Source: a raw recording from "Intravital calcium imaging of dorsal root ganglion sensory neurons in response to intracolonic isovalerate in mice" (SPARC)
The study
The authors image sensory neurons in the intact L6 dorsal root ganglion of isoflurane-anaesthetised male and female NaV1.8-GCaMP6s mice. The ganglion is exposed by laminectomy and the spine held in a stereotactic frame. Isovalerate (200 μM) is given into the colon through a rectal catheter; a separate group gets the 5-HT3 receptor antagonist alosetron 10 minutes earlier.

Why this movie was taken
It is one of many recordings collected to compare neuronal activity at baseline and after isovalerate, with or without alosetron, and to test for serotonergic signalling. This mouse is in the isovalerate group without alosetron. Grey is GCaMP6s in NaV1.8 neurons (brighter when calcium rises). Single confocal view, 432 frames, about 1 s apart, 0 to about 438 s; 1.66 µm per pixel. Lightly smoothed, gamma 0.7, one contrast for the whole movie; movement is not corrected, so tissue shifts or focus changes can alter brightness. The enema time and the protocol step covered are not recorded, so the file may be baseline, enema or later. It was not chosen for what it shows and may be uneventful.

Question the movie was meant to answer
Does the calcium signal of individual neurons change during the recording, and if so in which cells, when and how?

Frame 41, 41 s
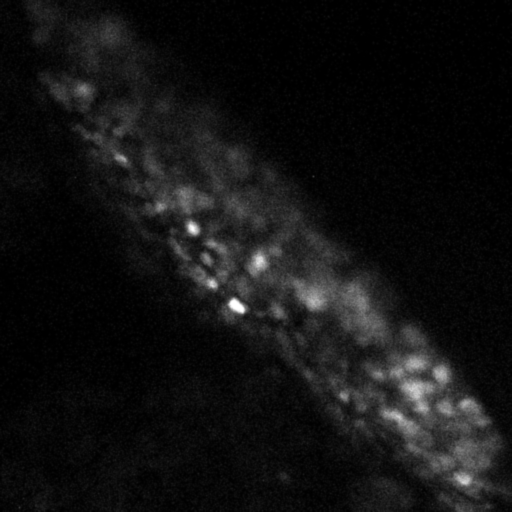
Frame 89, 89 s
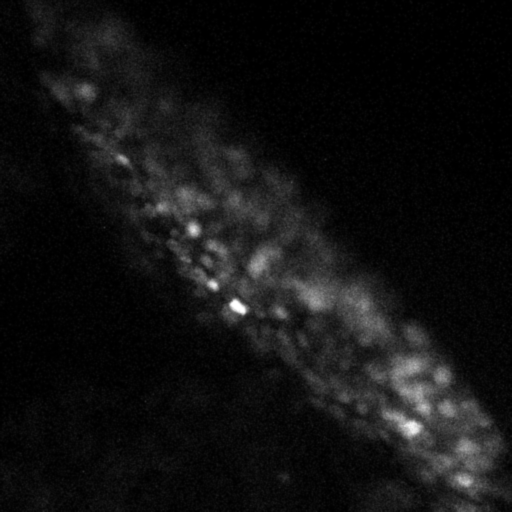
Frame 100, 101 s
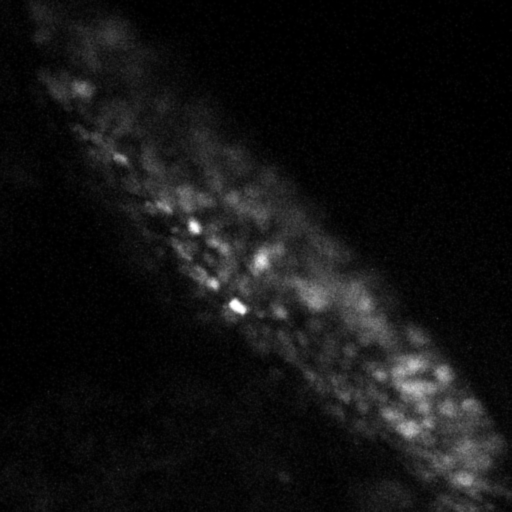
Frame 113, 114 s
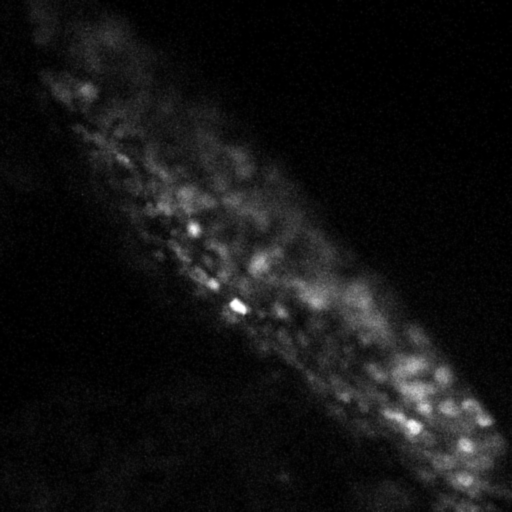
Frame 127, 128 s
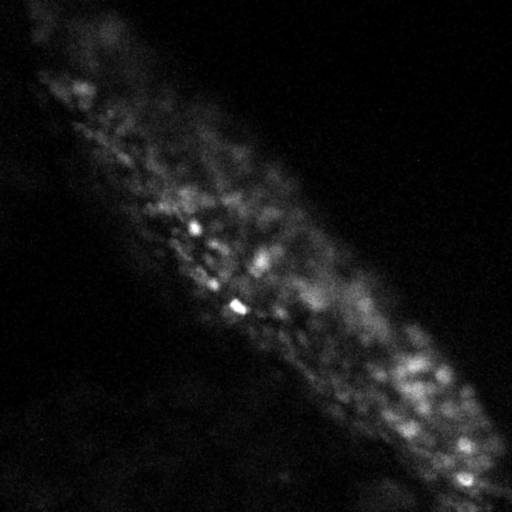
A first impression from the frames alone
The streak-like neighbour repeatedly lights up just before the recurrent neuron, then dims while it is bright. The notes treat these as independent cells, but an order recurs. The streak is bright from about 11 s before the soma rises near 17 s, near 45-49 s before 58 s, at 111 s before 113 s, at 141 s before about 144 s, at 196-200 s before 205 s, and from 256 s before the climb at 269 s. In the sheets the streak dominates at 137 and 200 s, while the soma dominates with a dim streak at 149, 187, 212, 274 and 312 s. Both are bright at 169, 237, 262 and 400 s, so the order is not strict alternation. The lead varies from about 2 to 13 s. Inference: one cell may help trigger the other through cross-depolarisation, extracellular potassium or shared satellite glia, or both may sample a slow peripheral event with different thresholds. Two similar periods drifting past each other could also give some such runs by chance.

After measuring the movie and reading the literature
No reliable firing order between neighbouring sensory neurons
Two close sensory neurons each flash about every 29 seconds, and although one lit up 1-13 frames before the other in 10 of 14 flashes, two unrelated cells with similar rhythms can do this by chance, so no link between them is shown.

Sensory neurons in a ganglion are not thought to contact each other by synapses, so a neighbour that reliably fires first would be striking. The decisive tests, circular shift and phase locking, came out against it; the causal test, silencing the leader, cannot be run here.

The 'streak' is not one cell. After drift correction, source separation resolves a nearly constant shaft, an active cell P at its lower end about 30 µm from the recurrent neuron A, and a small cell Q under A's edge. Part of the reader's early streak, near 14 and 49 s, is Q.

P and A each burst 14 times with the same mean interval, 28.7 frames. P rises 1-13 frames before A in 10 of 14 cases, but the lags run from 1 to 19 frames, one A burst has no fresh P burst, and A starts no burst for 22 frames after one P burst. Circular shifting gives p=0.079, phase locking p=0.58 and 0.35, and no lag is preferred (p=0.52 and 0.19). P is not brighter than chance before A rises, and its claimed dimming while A is bright is p=0.17.

Some measurements lean the other way. Interval shuffling gives p=0.036, and keeping only A's largest rises gives 9 of 11, p=0.046. Both are uncorrected for 12 ordered pairs and for choosing this pair after seeing it. Cell B also tends to follow P by 15-19 frames, at the edge of chance.

Distant cells produce the same appearance. Among pairs more than 100 µm apart, 9.6% of 760 show as high a lead fraction, 3.75% of 160 when periods match; simulated independent oscillators do so in 4.3% of runs. No close pair passes, 0 of 62 ordered pairs here and 0 of 24 in three other movies, though only 14 of the 62 have ten or more events in both cells. The same test recovers simulated followers in 58 of 62 of those pairs, but only 61% of the time if half the cycles are coupled.

The data are a single confocal view, not a projection. Raw, unregistered traces match registered ones (r=0.998), no frames repeat, and bleed or motion would not make P fall at A's isolated onsets. A saturates at peak, affecting heights, not onsets. Showing selected still frames did favour the apparent order.

Best account, inferred: two slow bursters of nearly equal period (about 82%). What sets the rhythm is untested. Published clustered firing is simultaneous and follows nerve injury (PMC12140901); nothing new remains beyond an unproven weak influence.

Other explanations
1. Weak or intermittent excitatory influence of P on A (K+, transmitter, satellite glia): about 8%. For: 10/14 leads in 1-13 frames against 43% expected; 9/11 for A's strongest onsets. Against: lags spread over 1-19 frames; no preferred lag (p=0.52, 0.19); an A burst at 181 with no new P burst; P burst at 66 followed by no A onset for 22 frames; closer neighbour Q shows no relation to A (0.50 vs 0.54).

2. Shared slow peripheral or vascular drive with different thresholds: about 7%. For: similar period in many cells. Against: far pairs show no excess (p<.05 in 2.1% of 2100). A few cells did fire together near frame 264, so shared events can be seen but do not set this rhythm.

3. Bleed-through, overlap or movement as the cause of the order: about 3%. Against: at 9 A onsets isolated from P, the P trace falls (-0.02 to -0.21) rather than rises; at 9 isolated P onsets the A trace also falls. Isolation partly selects for this, but bleed would give rises. Frame-to-frame shift at onsets (0.24, 0.23 px) is near the overall 0.21. Overlap does explain part of the reader's streak.

4. Mutual suppression ('streak dims while the soma is bright'): p=0.17, not shown; P falling after its own burst suffices.

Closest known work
PMC12140901 (opened by passages), the nearest. Same: in vivo DRG imaging of adjacent neurons active together. Differs: simultaneous, sporadic 'clustered firing' after nerve injury, linked to vessel movement; not a lagged recurrent pair. With no order established here, nothing is left as new.

PMC11024818 (opened by passages). Same: tests time-locking against a chance rate. Result: satellite glia not time-locked in naive mice. Differs: glial calcium, evoked stimulation.

PMC6625980 (opened by passages). Same: spontaneous GCaMP6s transients in DRG neurons (4.3% of cells under ketamine/xylazine, 14.1% awake). Differs: no pair timing in the passages read.

PMC6513768 (opened; no match for spontaneous, rhythm or burst): colorectal afferents, ex vivo.

PMC5017920 (Kim 2016, coupled activation of primary sensory neurons): tried, not in the open collection; title known from PMC11024818's references, content unread.

PMC4549732 (not opened; abstract opening): cross-excitation in ganglia considered chemically mediated.

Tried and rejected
- Lag tests with circular and interval-shuffled nulls, phase locking, derivative cross-correlation: one of several is below 0.05, none survives 12 pairs.
- Any-lag windows in all six local pairs: smallest p=0.098 (P-B, 5 frames), P-A 0.52 and 0.19.
- P to B: event-triggered peak near +19 frames leaves the pointwise band and cross-correlation peaks at 15 frames at the 95th percentile (0.40 vs 0.40); phase locking p=0.53/0.76. Reported as a counter-hint, not claimed.
- Q as true leader: none (0.50 vs 0.54).
- Onset thresholds: p ranges 0.046-0.109 over 18 settings; dropping chosen A onsets 0.07-0.11.
- Distance effect: none.
- First NMF and saturation plots sliced the time axis by mistake; redone in checks.
- other4 gave no usable cell and other9 no near pair, so they are uninformative.

